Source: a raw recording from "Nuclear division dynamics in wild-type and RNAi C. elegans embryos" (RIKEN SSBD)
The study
A collection of 3D time-lapse DIC recordings of early C. elegans embryos, either wild type (N2) or with one gene silenced by RNAi, made to measure nuclear division dynamics.

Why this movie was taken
It is one recording of many, not chosen for what it shows, so it may be uneventful. It shows one embryo after RNAi of baf-1 (B0464.7). The record lists a second baf-1 RNAi recording and four wild-type ones. Imaging is label-free DIC: there is no fluorescent marker, and grey levels reflect optical relief, not the amount of any molecule. The six panels (three across, two down, in reading order) are focal planes of the same embryo 3.5 µm apart, so a nucleus can pass from one panel to the next. Scale 0.158 µm per pixel. There are 178 frames, 40 s apart, 0 to 118.0 min; time since fertilisation is not recorded. Anterior is not marked. Each frame was shrunk and divided by its median brightness, so overall brightness changes cannot be read. 112 frames are missing and appear black, leaving about 66 usable; events within gaps cannot be timed exactly.

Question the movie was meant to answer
When, where and how do nuclei divide in an early embryo after baf-1 RNAi, and does this differ from wild type?

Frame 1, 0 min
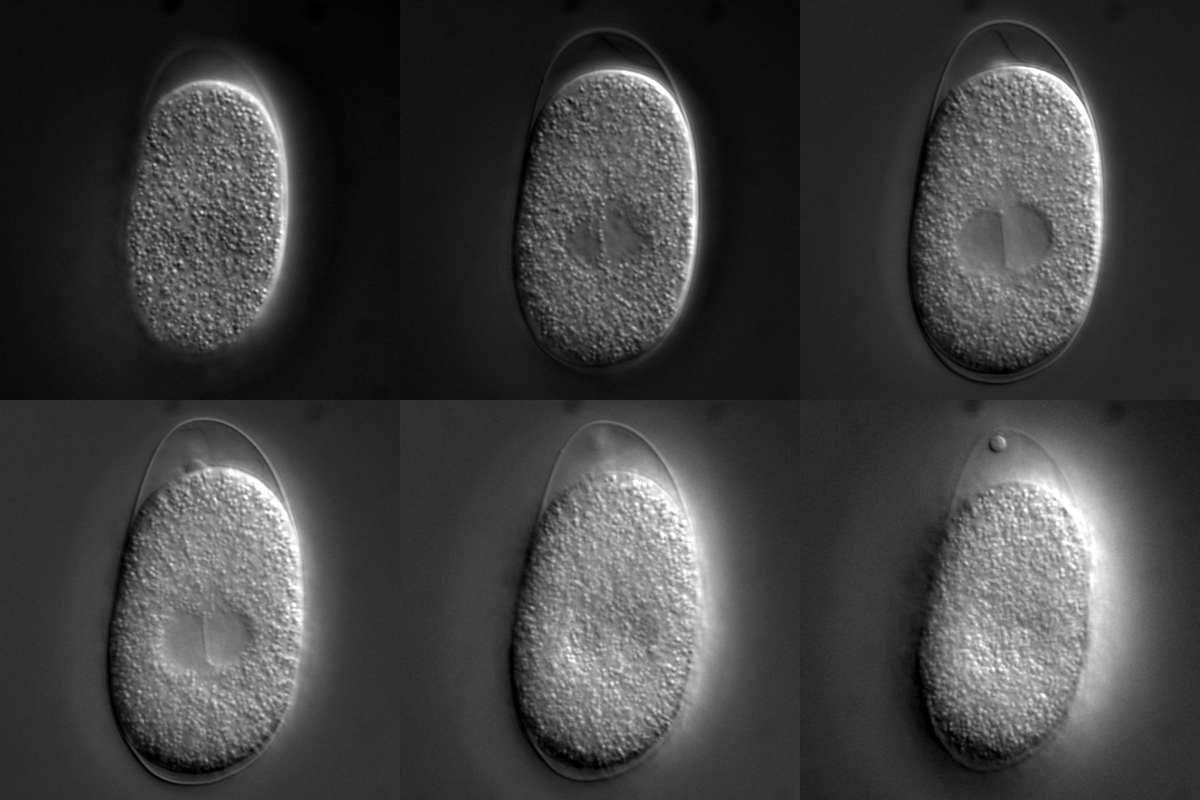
This is a one-cell *C. elegans* embryo inside its eggshell. Yolk granules roughen its cytoplasm in DIC, while nuclei exclude them and look smooth. Normally, the sperm and egg pronuclei meet, and the pair centres and rotates until its two centrosomes lie along the long axis. The envelopes then break down, a shared spindle forms, and an unequal division produces a larger anterior AB and a smaller posterior P1. The experiment asks what happens when BAF-1 is depleted. This small protein binds DNA and links chromatin to lamin and LEM-domain membrane proteins; in other studies its loss causes chromatin bridges and misshapen, poorly rebuilt nuclei after mitosis.

The zygote is now late in its first cell cycle, before division. Its two pronuclei are pressed together across a sharp, straight interface in the middle planes. Both are large, similar in size and still bounded, so these nuclei can form and exclude granules; knockdown strength remains unknown. The interface runs along the long axis, suggesting rotation is essentially complete, although the centrosomes are not resolved. The pair sits slightly off-centre, away from the end with the wide eggshell gap. A small round body there, probably a polar body, suggests that end is anterior.

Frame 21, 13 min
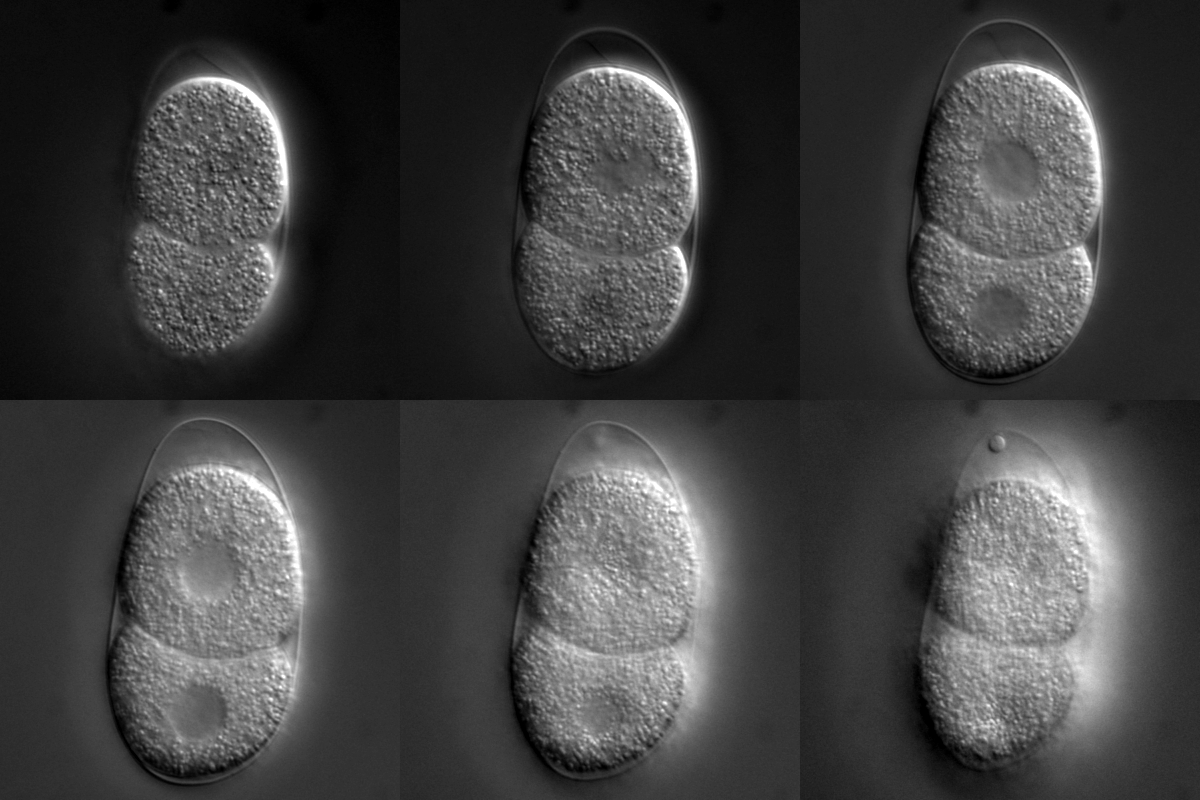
The zygote has gone through mitosis and divided unequally, and both daughters have now rebuilt interphase nuclei. By 2 min the pronuclear boundaries are gone and a granule-poor spindle region runs along the long axis. A gap hides anaphase, but at 5.3 min the cleavage furrow is caught part-way in, cutting from both flanks between two granule-poor centrosomal areas, and by 7 min cleavage is complete. The larger cell lies toward the presumed anterior end, supporting its identity as AB and the smaller as P1.

At 7 min both new nuclei are small and lie only about 4–6 µm from the cleavage plane, with clear, probably centrosomal areas on their far sides. Such closeness might suggest lagging or bridged chromatin, but a wild-type embryo from the same study shows it at the same step, so it is ordinary post-mitotic geometry; DIC cannot show a fine bridge. The nuclei then separate and swell, probably through nuclear import, until AB's is large and central and P1's smaller and more posterior. Their fairly smooth outlines argue against complete failure of envelope assembly. AB also rounds, bulging into P1, probably as cortical tension rises before its next division.

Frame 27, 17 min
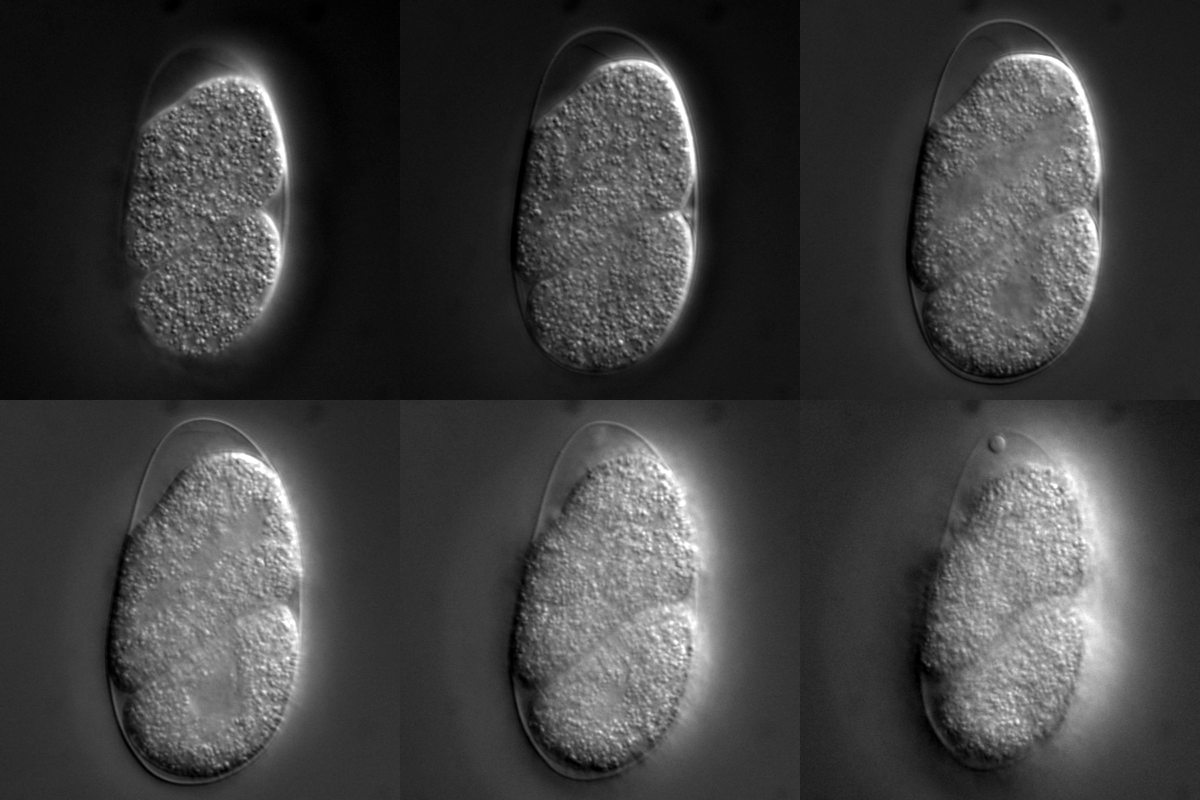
AB enters mitosis ahead of P1. Its nucleus loses its sharp edge by 15 min and is only a faint patch by 16 min, consistent with envelope breakdown, while P1's nucleus remains clearly bounded. AB going first is normal: in wild type it leads P1 by about two minutes, through richer PLK-1/CDC-25 activity and a checkpoint delay in P1.

Within about a minute AB then stretches obliquely, and a granule-poor band, probably an anaphase spindle with its asters, runs diagonally through it. AB's spindle normally forms across the long axis; here the tight shell probably makes it skew as it lengthens. One side of AB slides posteriorly, tilting the AB–P1 border and pushing P1 aside. This skew normally sets which daughter becomes ABp, hence the dorsal side. No AB furrow is clear yet.

P1's clear area is now elongated and less crisp, suggesting it is entering mitosis too. So baf-1 RNAi has not blocked mitotic entry or spindle elongation; DIC cannot exclude chromatin bridges.

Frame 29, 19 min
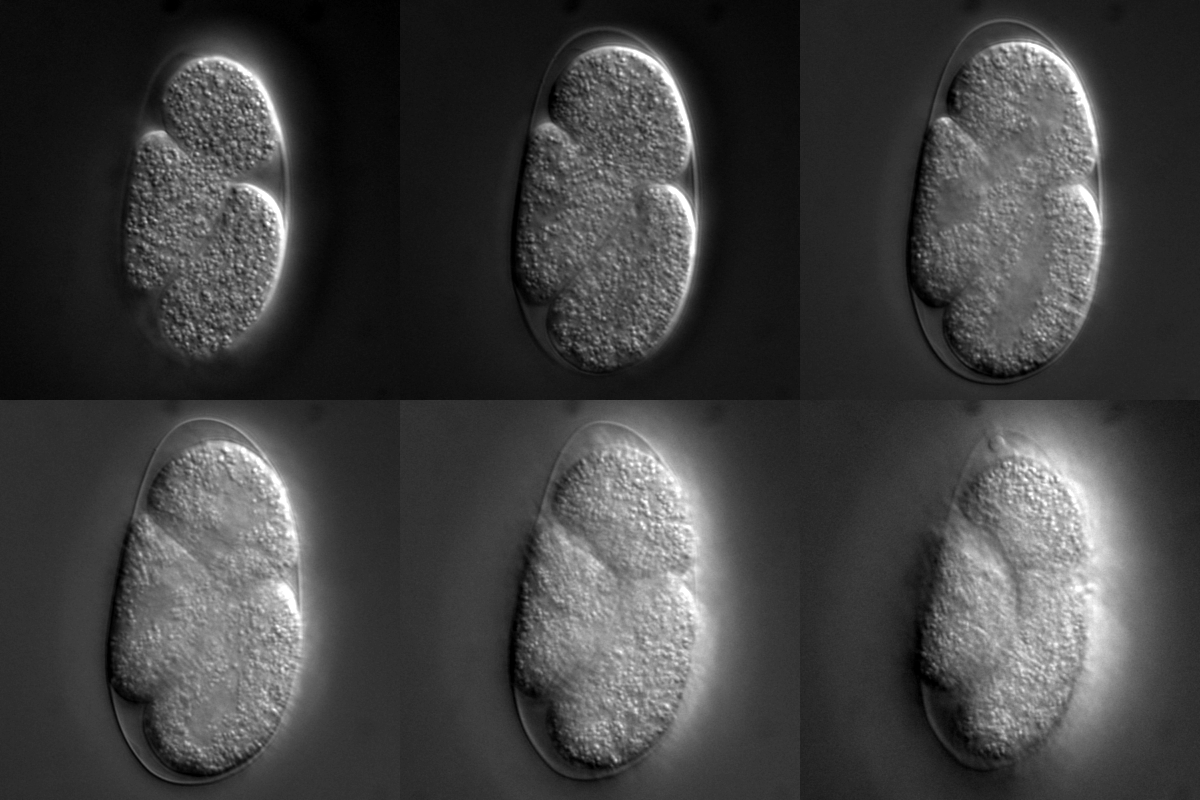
AB is now completing cytokinesis, while P1 follows it into anaphase. A cleft indents AB at 18 min and deepens by 19 min, separating a rounded anterior cell from a sister lying along P1's flank. An actomyosin ring positioned by the spindle normally drives this constriction; the middle planes do not show whether it has fully closed. As the daughters round, the anterior one fills much of the former eggshell gap. These are presumably ABa and ABp, which would make ABp's side dorsal and the side where P1 now lies ventral.

P1 has lengthened, and its clear area has stretched into a narrow band along the cell, probably an elongating anaphase spindle; no P1 furrow is clear. This places P1 roughly two minutes behind AB, close to the usual wild-type lag. The timing and geometry of division therefore look near normal. The better test of baf-1 loss will be how the daughter nuclei reassemble; the clear patches in AB's daughters do not yet have crisp nuclear outlines.

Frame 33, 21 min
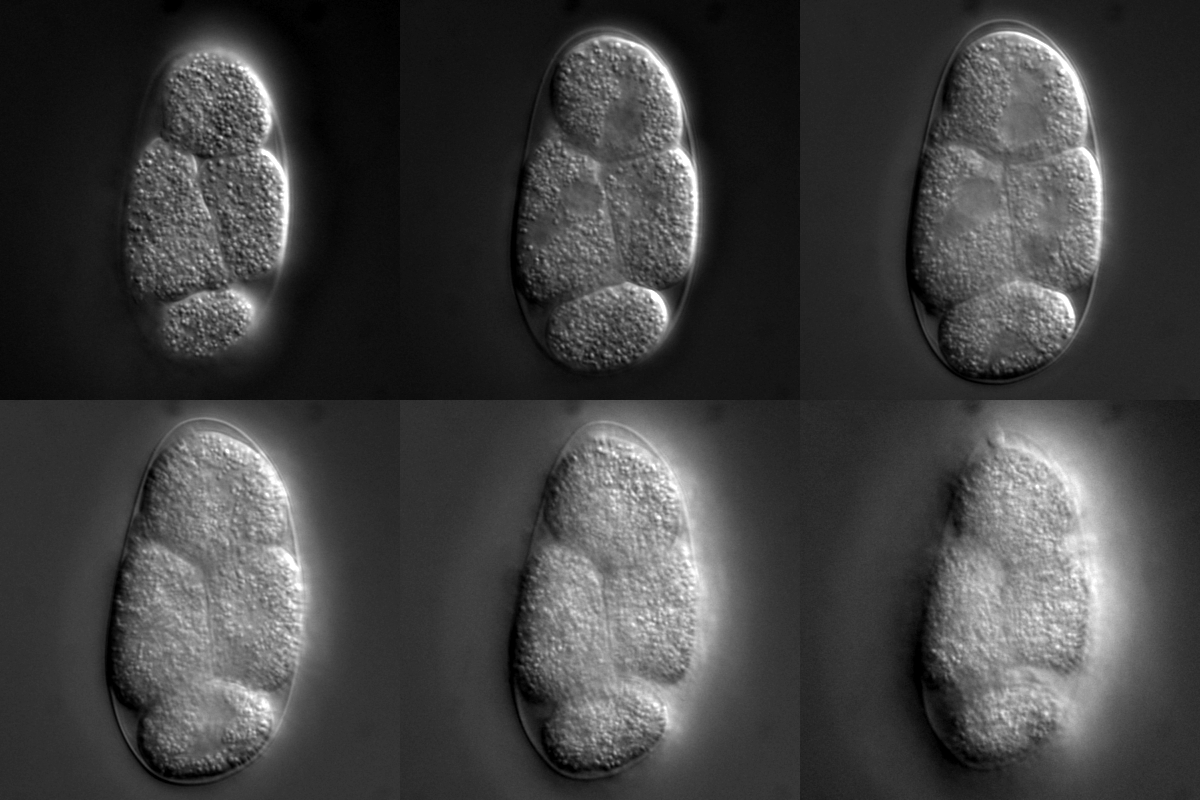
P1 has now completed its unequal division, giving a four-cell embryo. By 20 min a cleft cuts into P1 well toward its posterior end, confirming that the clear band was an anaphase spindle, and by 21 min a border separates a large cell beside ABp from a small posterior cell. These are EMS and P2. The off-centre cut fits PAR polarity shifting P1's spindle posteriorly, so cortical polarity appears to survive baf-1 RNAi.

AB's division also looks finished, with continuous borders around ABa and ABp. The cells press into the usual diamond, with ABp and EMS flattened together between ABa and P2. P2 touches both, contacts through which it normally signals by Notch to ABp and Wnt to EMS.

A compact, rounded clear area in ABp, near ABa, is probably its re-forming nucleus. ABa's area is larger and less regular, and EMS shows two patches, perhaps nucleus and centrosome. These nuclei are too young to call any irregularity a baf-1 defect.

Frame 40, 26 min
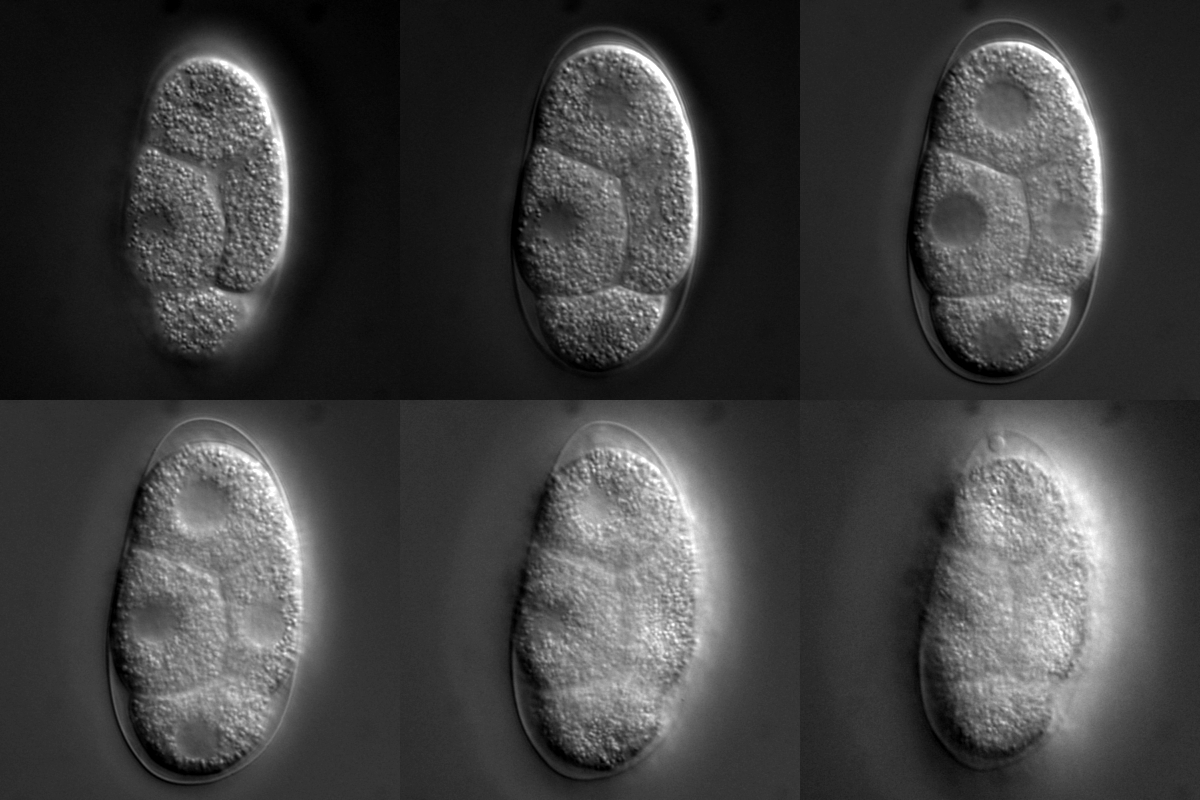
All four cells are now in interphase, each with a single recognisable nucleus, so this embryo can rebuild granule-excluding nuclei at the four-cell stage despite baf-1 RNAi. At 22 min ABa and ABp already held rounded clear areas; by 26 min these are large, smooth nuclei spanning several planes. ABp's nucleus has moved away from ABa toward the middle and outer side of its cell, probably drawn by centrosomal microtubules while import swells it. The EMS and P2 nuclei are smaller, as expected from P1's later division. P2's looks slightly angular in one plane but rounder in the next, too weak to call a defect. No obvious extra nuclei appear, though small fragments or DNA bridges could escape DIC.

The cells have also compacted: surface clefts have largely smoothed out, contacts have flattened, and the anterior eggshell gap has reopened. Falling cortical tension after mitosis, together with cadherin adhesion, probably drives this.

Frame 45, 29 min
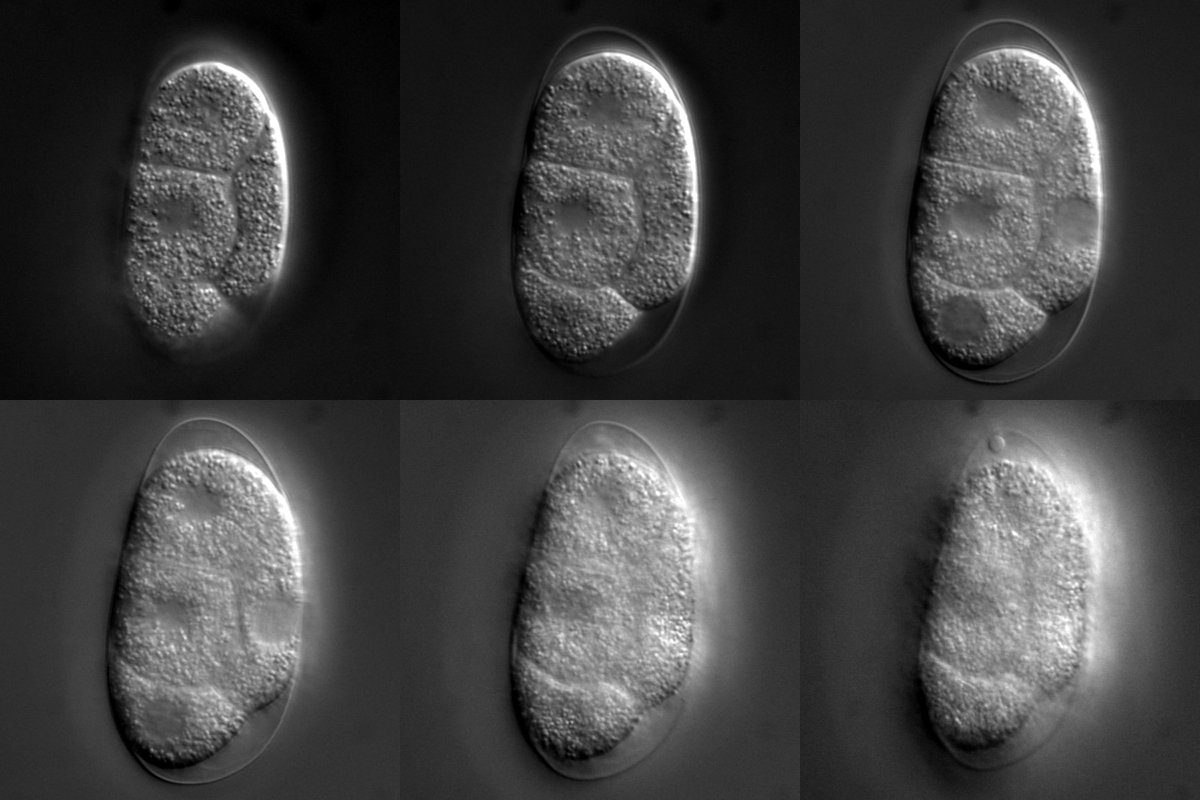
ABa and ABp are entering mitosis together, ahead of EMS and P2. Their large round nuclei have become smaller, angular clear patches with soft edges, consistent with envelope breakdown and early spindle assembly. EMS and P2 still hold rounded, bounded nuclei, which look larger than at 26 min, as expected for interphase growth. The AB sisters normally divide near-synchronously and first, and about 14 minutes have passed since AB's own breakdown, so cycle timing shows no obvious baf-1 delay. Neither has reached clear anaphase; these spindles usually lie left–right, largely along the viewing axis, which would make them hard to see here.

The cells also rearrange. The ABa–ABp border straightens, and P2 and its nucleus shift toward the dorsal, ABp side, opening a gap beside EMS while P2 still touches both neighbours. Changing cortical tension and adhesion in the tight shell probably drive this; DIC cannot identify the force. P2's nucleus is now smoothly rounded, which weakens the earlier hint of an angular shape.

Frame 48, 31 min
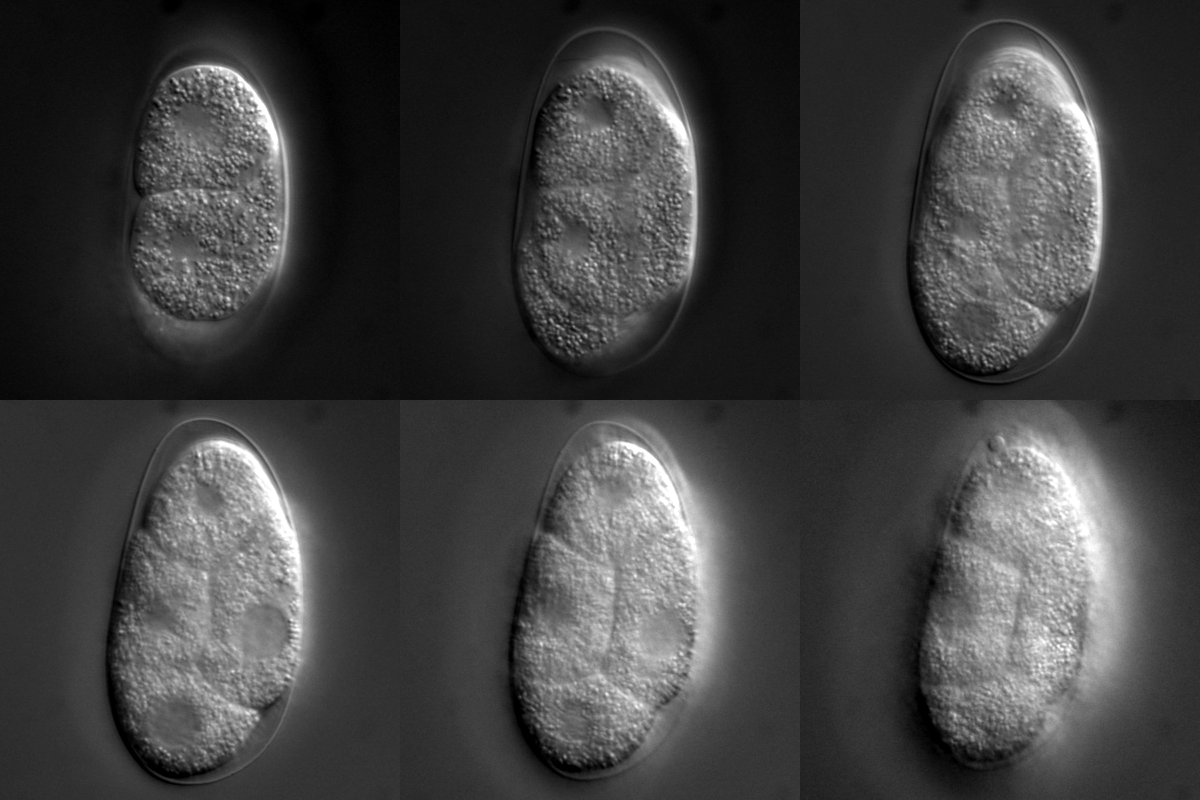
ABa and ABp are now dividing across the embryo, largely along the viewing axis, as expected for their left–right division. By 31 min each shows clear areas near both faces of the embryo, probably the separating poles and chromatin of an anaphase spindle seen end-on. At one face, their daughters round up and squeeze EMS and P2 out of that plane, while EMS's nucleus shifts toward the other face. ABa also pulls away from the anterior shell at mid-depth, probably as its furrow ingresses, but completed cytokinesis is not visible.

The ABa–ABp border becomes offset between faces, more posterior at one and more anterior at the other. This resembles the actomyosin-dependent chiral skew that normally places left daughters ahead of right ones, though handedness depends on the uncertain viewing orientation.

EMS and P2 keep round, bounded interphase nuclei, preserving lineage asynchrony. So no gross baf-1 block to anaphase appears; bridges remain untestable until daughter nuclei reform.

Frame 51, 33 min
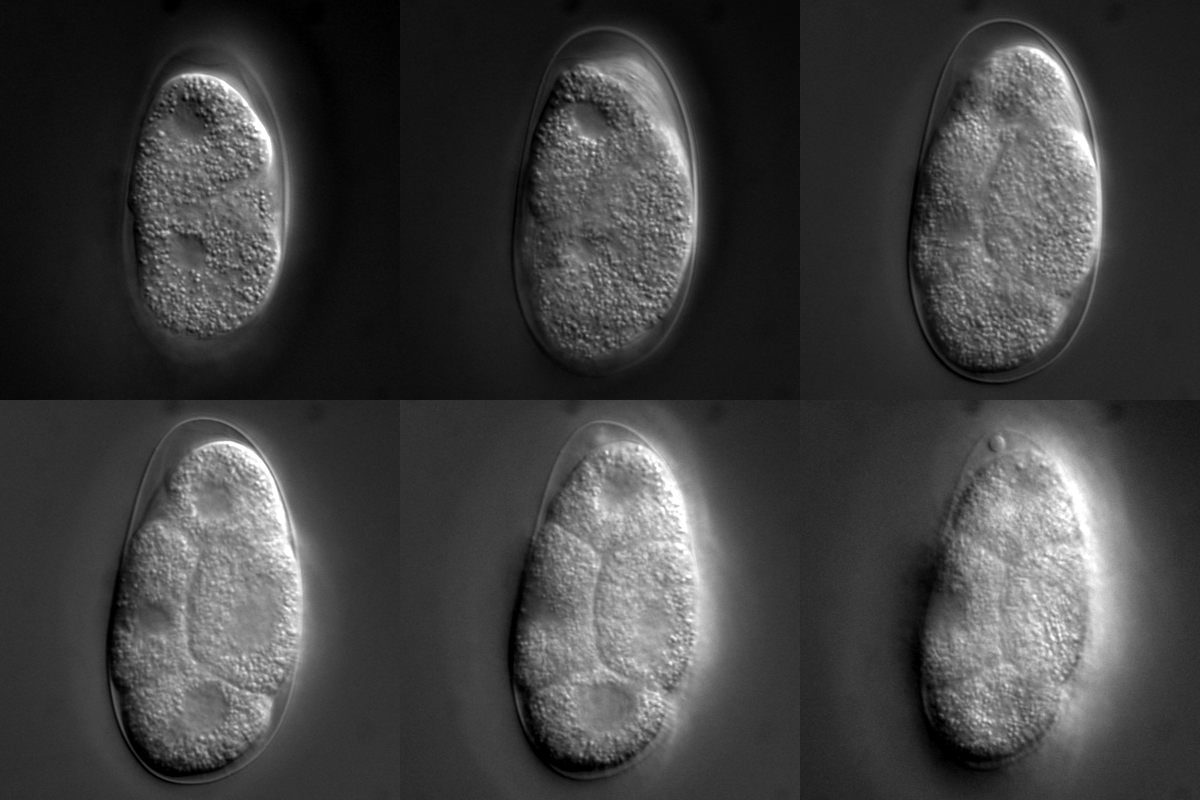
EMS is now entering mitosis, following the AB daughters, while P2 stays in interphase. At 31 min EMS held a sharply bounded nucleus near its outer edge; by 33 min only a broad, soft-edged clear area remains nearer the cell's middle, consistent with envelope breakdown. EMS also rounds up, its border bowing into the neighbouring ABp daughter, as mitotic cortical tension would produce. Its spindle axis is not yet visible; P2's Wnt and Src signals normally turn it along the anterior–posterior axis.

ABa and ABp have moved on to late division, probably making six cells. Compact clear areas, probably re-forming nuclei, sit near both faces, and indentations deepen around the ABa pair at mid-depth. The furrows lie nearly parallel to the image planes, so closure cannot be confirmed. These patches are too young and blurred to judge for baf-1 defects.

P2 keeps a large, smooth, bounded nucleus, so the AB, EMS, P2 order remains as in wild type.

